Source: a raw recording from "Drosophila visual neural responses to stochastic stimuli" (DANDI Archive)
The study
The authors image neurons of the motion-detection circuit in the optic lobe of living Drosophila by two-photon microscopy while the flies view visual stimuli. They alter ion channel expression in single cell types to ask how the timing of inputs to the direction-selective T4 and T5 cells sets the speed tuning of motion detection.

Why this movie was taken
It is one of many recordings, here a female control fly (label Mi1_ArcLD, no manipulation listed); other files include flies expressing the sodium channel NaChBac in Mi1. Mi1 neurons, excitatory medulla inputs to T4, carry the voltage indicator ArcLight, which dims slightly on depolarisation. One grey panel shows fluorescence (930 nm excitation). The 195 frames cover 0 to 59.69 s, about 0.31 s apart, from the middle of a longer session; each averages 4 raw frames, so fast signals are blurred. Times assume 13 Hz; the series header says 3 Hz, taken to be an error. Light smoothing, fixed contrast, gamma 0.8, enlarged 2x; apparently motion-corrected already, so black margins or jumps may occur; bleaching uncorrected. Scale and orientation are not recorded. Visual stimuli were used, but what was shown during this clip is not stored. Stripes or uniform flicker are probably stray stimulus light. Nobody chose the clip for its content.

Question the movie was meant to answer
How does the membrane voltage of Mi1 neurons vary over time in control flies during visual stimulation, and is any change visible in this clip?

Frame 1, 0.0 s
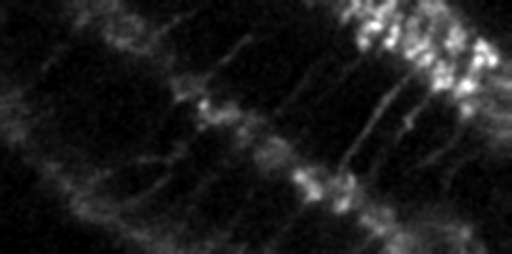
Mi1 neurons repeat once per visual column across the fly's medulla. From other work, each belongs to a single column [PMC5435463], sends one neurite through the layers, receives glutamatergic input on its branches in M1 and M5, and has its output in M9/M10 [PMC6845231]. Light increments reduce glutamate release onto it, chiefly from L1, and Mi1 depolarises in a graded way. The sign change depends on glutamatergic and GABAergic inhibition spread over several synapses, not on the L1 synapse alone [PMC6845231]. Mi1 is cholinergic and probably excites T4 dendrites in M10 [PMC5435463]; its time course is thought to help set which motion speeds T4 prefers. ArcLight, in the membrane, should dim slightly when Mi1 depolarises and brighten when it hyperpolarises. This control fly is the baseline against which NaChBac flies are compared.

The layered architecture is clear here: thin neurites cross dark neuropil between three arbor bands, a bright clumped one, a fainter middle one and a diffuse one at the far side. The middle band is probably M5; without recorded orientation, I cannot say which outer band is M1 and which M9/M10. Clumps within the bands are probably the branches and varicosities of individual columns, and at least one middle-band arbor already has a dim centre.

The arbors look intact, without obvious beading or fragmentation, but one frame cannot give their voltage. Brightness differences between bands probably reflect indicator expression, membrane density and focal depth, so polarisation must be judged by following the same arbor over time.

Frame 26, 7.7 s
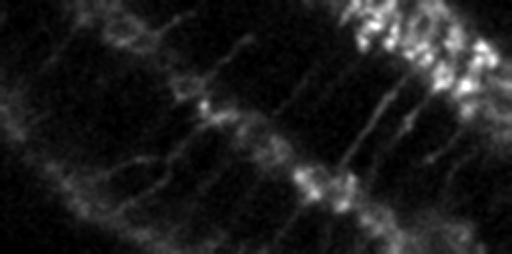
The Mi1 arbors share small, slow brightness changes that are hard to see by eye. For the first 2 s the bright outer band is about 4% and the other bands about 2% above the level they hold from 2.5 to 7 s; just after 7 s all bands and the neurites begin to brighten together again, by several percent. In ArcLight, brightening is the direction of hyperpolarisation, and the size suits a graded response. A change in laser output or focal depth would also scale all the labelled membrane, so without the stimulus record I cannot call it voltage. No lasting shift is visible in single frames, and opposite changes in neighbouring columns could still cancel.

The connecting neurites look patchy, including one beside the outer band near 3.7 s. These breaks last single frames, strike each neurite independently and stay within photon noise, so the processes probably remain in place. A neurite can be followed from the middle band to a fork toward the far band, perhaps one Mi1 process branching or two overlapping.

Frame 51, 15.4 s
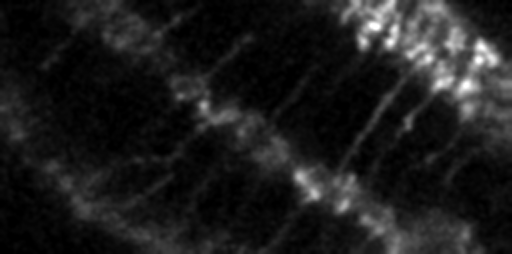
The shared brightening of the Mi1 arbors that began near 7 s proves brief: outer band, middle band and neurites stand about 4% above their earlier level until roughly 8.4 s, then return by about 9 s. From 9 to 15.4 s they settle near, or a percent or so below, where they were before it. If this is voltage, it is a hyperpolarisation of about a second and a half common to all the columns in view; a dip and recovery in laser output or focus would look the same. The small decline afterwards could be bleaching or a slight depolarisation, which this record cannot separate.

The thin neurites stay in place. The neurite with a swelling along its shaft keeps that swelling, and although the stretch beyond it and the fork's second branch look interrupted in some frames, averaging a couple of seconds shows them continuous. Those gaps therefore say nothing about focus or about whether the fork is a true branch; both branches meet the parent in the average, which fits one branching process or two overlapping ones.

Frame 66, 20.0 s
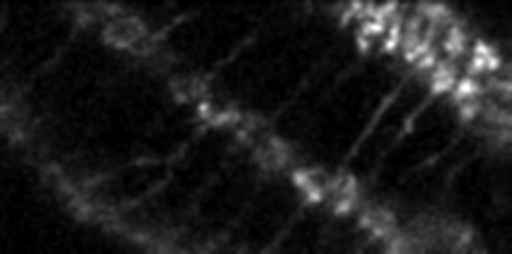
Mi1 arbors hold a steady shared brightness from 15.4 to 20.0 s, level to within about 1%, so these columns show no common sustained depolarisation or hyperpolarisation. Brief or opposite responses in single columns could still be hidden.

The Mi1 anatomy is stable too. Both branches near the far band meet the parent neurite throughout the interval once a few frames are averaged. One Mi1 process dividing before its terminal layer is possible, but two neurites crossing at slightly different depths would look the same. In other work each Mi1 stays within one column [PMC5435463], so a branch reaching well beyond its own column would be unexpected.

Two middle-band arbors have a ring-like outline, with the rim nearly twice as bright as the centre, and neither ring sharpens measurably here. Because ArcLight sits in the membrane, a ring could be the rim of a swelling, or fine Mi1 branches surrounding unlabelled processes of the same column. Its constancy makes it part of the arbor's structure rather than a momentary change of focus or voltage.

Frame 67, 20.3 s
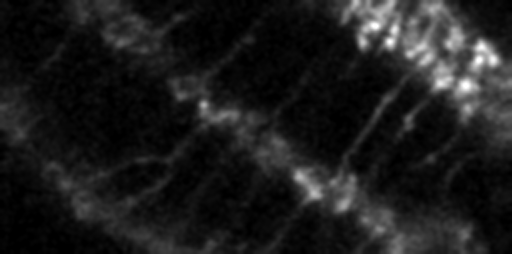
Mi1 shows no voltage change I can resolve across this single 0.3 s step: the bright clumps of the outer band and the paired middle-band arbors keep about the same brightness. In other work, Mi1 responds to a brief flash within roughly a tenth of a second, so one averaged frame could contain and dilute much of such a response.

The fine structure appears to change because the whole picture steps slightly sideways at 20.0 s and back at 20.3 s, with all three bands moving together. That is small tissue motion or its imperfect correction, not a cellular event. Once it is allowed for, the middle-band rings and the fork are unchanged within noise. The arbors and neurites therefore keep their shape, as expected for membrane that cannot be rebuilt this quickly. Neither frame decides whether the fork is one Mi1 branching or two neurites overlapping.

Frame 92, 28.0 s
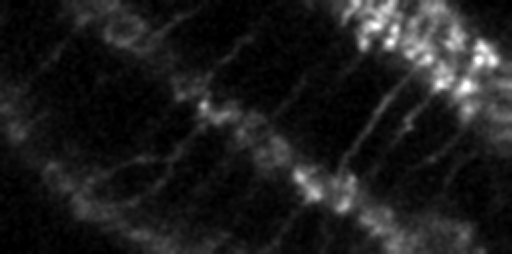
Mi1 arbors show no lasting shared shift from 20.3 to 28.0 s: their common brightness stays within about 1% of its level before, with a slight rise in the last second that is close to the noise. Small or brief graded responses could still be hidden. The rung-like bars beside the outer band keep their pattern through the clip so far and move with the arbors when the picture steps sideways, so they are probably labelled Mi1 membrane at the band's edge rather than stray stimulus light.

The upper end of the long neurite and the far branches of the fork look weak near 24.0 s, but each stays within its ordinary frame-to-frame noise and none is lost. Two small sideways steps of the picture, at 25.2-25.5 and 27.4 s, also alter the fine detail without any cellular change.

The two middle-band rings persist with unchanged contrast, and dim gaps in other arbors are weaker. If this band is M5, Mi1 branches may be wrapping unlabelled partners, perhaps L1 terminals; in other work glutamatergic input reaches Mi1 in M1 and M5 [PMC6845231].

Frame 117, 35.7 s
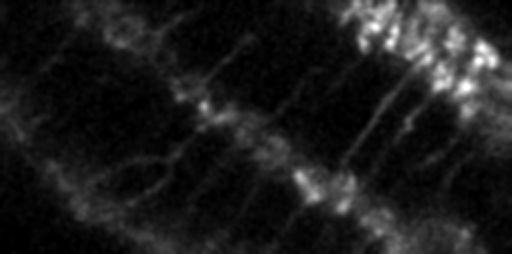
Mi1 arbors again show no lasting shared change from 28.0 to 35.7 s; their common brightness ends within 1% of where it began. Any graded responses to the stimulus remain too small, too brief or too unsynchronised across columns to separate here.

The neurites stay where they were. The long neurite's upper end dims by about a quarter of its contrast at 32.0 s and the curved neighbour looks stronger, but both changes are single-frame and within noise, and across the record the two do not trade off against each other. They therefore give no evidence for opposite polarisation or for processes passing through focus. From about 31 s the picture steps sideways more often, for example at 32.0, 33.5 and 35.4 s; all bands move together, so this is slight tissue motion or its imperfect correction.

The faint parallel neurites beside the fork are probably Mi1 processes of adjacent columns heading to the far layer. They keep the brightness they had earlier, so they are neither growing nor newly entering focus.

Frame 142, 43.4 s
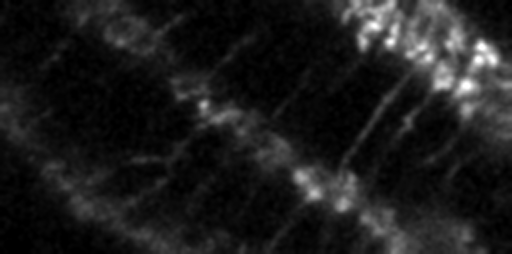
Mi1 voltage shows no lasting shared change through 43.4 s: outer-band clumps, middle-band arbors and neurites keep a common brightness steady to within about 1%, so no sustained polarisation across these columns is visible.

The neurites reveal wiring rather than activity. Thin processes can be followed most of the way from the outer to the middle band, as expected for the shafts that link the layers of each Mi1. Their breaks into faint pieces in single frames are noise, so they do not show whether a shaft runs obliquely. The parallel neurites beside the fork stay at the same brightness, and both fork branches remain: one dims in its far part near 43.4 s by about a fifth of its contrast, no more than its usual scatter.

The swelling on the neurite near the outer band stays in place throughout. Transported membrane cargo would probably have moved in that time, so this is more likely a fixed varicosity or short side branch.

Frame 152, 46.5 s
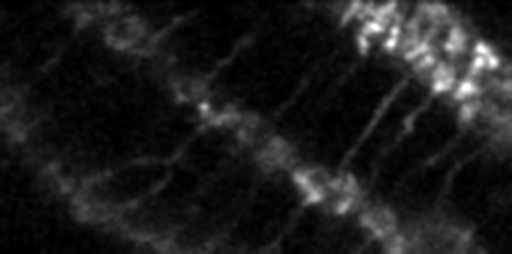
Mi1 voltage still shows no lasting change through 46.5 s: the arbors' shared brightness stays where it was, within about 1%, so these columns show no common sustained polarisation.

The Mi1 neurites keep their layout. Both fork branches run from the shared parent toward the far band, at 44.0 and 46.5 s and in the frames between, with no branch truly lost and regained. Their steady junction is consistent with one Mi1 process dividing before its terminal layer, but a repeated view at one depth cannot exclude two overlapping neurites. The neurite with the swelling continues beyond it toward the middle band, so the swelling sits along a through-going shaft rather than at a tip.

The picture steps slightly sideways at 44.0-44.3 and 46.5 s. The long neurite and the curved process farther along the outer band both keep their ordinary brightness at 46.5 s, so there is no exchange between them to explain by focus or by opposite voltage changes.

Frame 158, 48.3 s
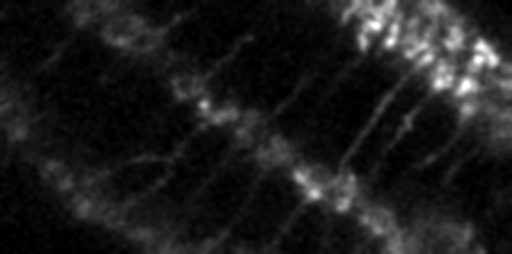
Mi1 voltage again shows no lasting change through 48.3 s: the arbors' shared brightness is unchanged within about 1%, so any graded responses stay below what this clip can resolve.

The picture stays shifted slightly sideways until 47.7 s and is back by 48.3 s, with all bands moving together. This may be slow brain movement that motion correction follows in small jumps. The arbors and neurites keep their shapes and relative brightness through it, so there is no sign of jitter in depth. The long neurite and the curved process differ from frame to frame only by noise, which carries no information about depolarisation.

The parallel neurites between the middle and far bands remain beside the fork at their usual brightness. Their constancy supports fixed Mi1 processes of adjacent columns.

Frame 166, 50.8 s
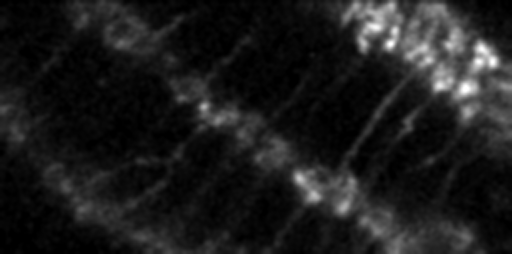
Mi1 arbors may begin to dim together after about 49 s: by 50.8 s their shared brightness is 1-2% lower than in the seconds before. Dimming is the direction of depolarisation in ArcLight, but a change this small is near the noise for so short a stretch, and bleaching, laser output or focus could produce it.

The Mi1 processes stay in view. The long neurite remains joined to its outer-band arbor, both fork branches persist, and the faint parallel neurites keep their brightness when a few frames are averaged. Apparent weakening of a fork branch at 49.8 s, and the curved process briefly linking to its arbor, are single-frame noise and so do not report voltage, remodelling or depth movement.

The swelling keeps its place but looks angular, with a small offset in the shaft. That suggests a kink or short side twig more than a rounded varicosity, although it is near the resolution limit.

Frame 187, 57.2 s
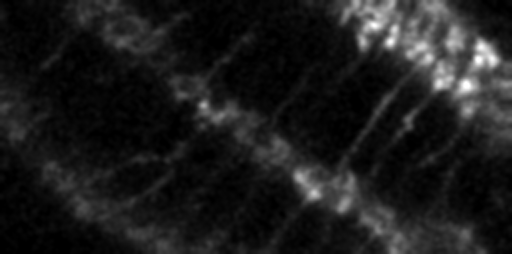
Mi1 arbors share a small, brief dimming. From about 50 to 54 s the outer band falls some 2-3% and the other bands and neurites about 1.5% below their level before 50 s, with partial recovery by 55 s. Such a dip is in the direction of depolarisation and could be a response common to these columns. It could equally come from laser output or a slight change of depth, and the lower level that remains fits slow bleaching. In other work, graded responses of this kind emerge by averaging each column over repeated, timed stimuli, which is not possible here without the stimulus record.

The neurites change little. The long neurite's upper end at 51.7 s and the curved process beside it vary only within noise, so nothing here shows an exchange or tilting of the tissue. One exception is the shaft between the swelling and the outer band, which has become about a tenth dimmer than it was around 45 s while the stretch beyond the swelling has not. So local a change fits slight drift in depth better than voltage spread along one shaft.

The swelling keeps its place and angular offset throughout, strengthening the case for a fixed kink or twig rather than moving cargo.

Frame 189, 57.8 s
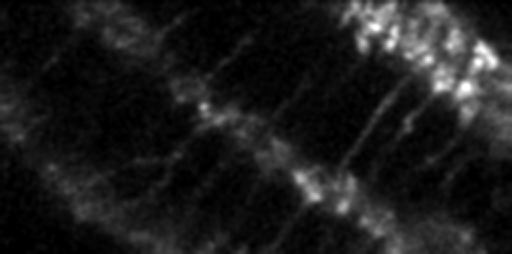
Mi1 voltage shows no change I can resolve over this 0.6 s: the brightest outer-band clumps and the brightest middle-band pair vary within noise, so a graded response in these columns would still be hidden.

One small outer-band arbor looks more tapered toward the curved process below it, but the signal at its base rises no more than it does from frame to frame elsewhere in the record, so no change of shape is established. Averaged over time, the curved process does lead up to this arbor, which fits the base of a column's arbor where branches gather into the connecting neurite.

Both fork branches are clear at 57.5 s and look patchier at 57.8 s, again within noise, while their parent can be followed into the middle-band arbor. That continuity is compatible with one Mi1 process leaving the middle band before dividing, although overlap in depth is not excluded.

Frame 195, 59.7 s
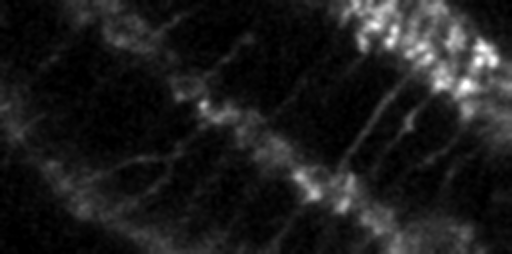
Mi1 arbors end the clip at a steady shared brightness, level within about 1% over these last 2 s and some 3-4% below the first seconds. Bleaching is the simplest reading of that net decline, but a slight depolarisation would also dim ArcLight. For this control fly, a large, lasting polarisation shared by these columns is excluded; small graded responses to the stimulus would need averaging by column and stimulus time to detect.

The small outer-band arbor's apparent rounding and tapering between 58.2 and 59.4 s is only noise, although a neurite base remains possible.

Both fork branches can be followed from the parent to the far band at 59.1 and 59.7 s; the patchiness at 59.4 s is noise, not a segment leaving focus. One Mi1 process dividing before its terminal layer remains a reasonable reading. In other work Mi1 keeps to one column [PMC5435463], so the division would be expected to stay local, and two overlapping neurites of neighbouring columns are a real alternative.

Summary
Mi1 neurons carry light-increment signals through each visual column of the medulla. In other work, brightening reduces glutamatergic input from L1 and Mi1 depolarises in a graded way, with glutamatergic and GABAergic inhibition at several synapses sharing the sign change [PMC6845231]; its acetylcholine probably excites T4 dendrites [PMC5435463], and the timing of its voltage is thought to help set T4's speed tuning. ArcLight in the membrane should dim slightly as Mi1 depolarises.

Here Mi1 arbors form a bright clumped outer band, a middle band (probably M5) and a diffuse far band, linked by thin neurites. The arbors and neurites keep their shape and connections from 0 to 59.7 s. Breaks in neurites are single-frame photon noise, independent between processes, rather than loss of focus, growth or voltage; one shaft near the outer band does dim slowly, by about a tenth, after 45 s. Brightness shared by all bands varies slightly: 2-4% higher in the first 2 s, about 4% higher from 7 to 8.4 s, about 2% lower from 50 to 54 s, with a net decline of 3-4%.

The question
The movie answers the question only partly. There is no large, lasting polarisation common to these columns. Small shared changes do occur, and the arbors vary together from frame to frame about twice as much as independent noise would allow. Their size and direction would suit graded voltage: a hyperpolarisation near 7-8 s, a depolarisation near 50-54 s. Changes in laser output or depth would scale the label in the same way, and bleaching explains the net decline, so voltage is possible but not shown. The brightening at 7-8 s is not explained by sideways motion of the picture, and its proportional size makes additive stray light unlikely. Responses faster than the averaged frames, or opposite ones in neighbouring columns, could be hidden. The time course of Mi1 voltage needs the stimulus record and averaging by column, and one control clip says nothing about NaChBac's effect.

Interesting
1. A process leaving the middle band appears to divide before the far band, and both branches meet the parent throughout the clip. One Mi1 may split before its terminal layer, or two neurites may overlap. Since Mi1 keeps to one column in electron microscopy [PMC5435463], a reach into other columns is unlikely. Sparse single-cell labelling with a z-stack, or connectome tracing, would decide.

2. Two middle-band arbors have dim centres for the whole clip, with rims nearly twice as bright. Mi1 branches may surround unlabelled partners, perhaps L1 terminals, since glutamatergic input reaches Mi1 in M1 and M5 [PMC6845231]. The rings are stable structure, but partner identity is speculative, and a swelling's membrane rim could look similar. Co-labelling L1 or electron microscopy would decide.

3. A swelling on one neurite between the outer and middle bands stays in place for the whole clip. It is probably a fixed twig, kink or varicosity, not moving cargo; I am fairly sure it is fixed, unsure what it is. High-resolution imaging with a presynaptic marker such as Bruchpilot could show whether it holds synapses.

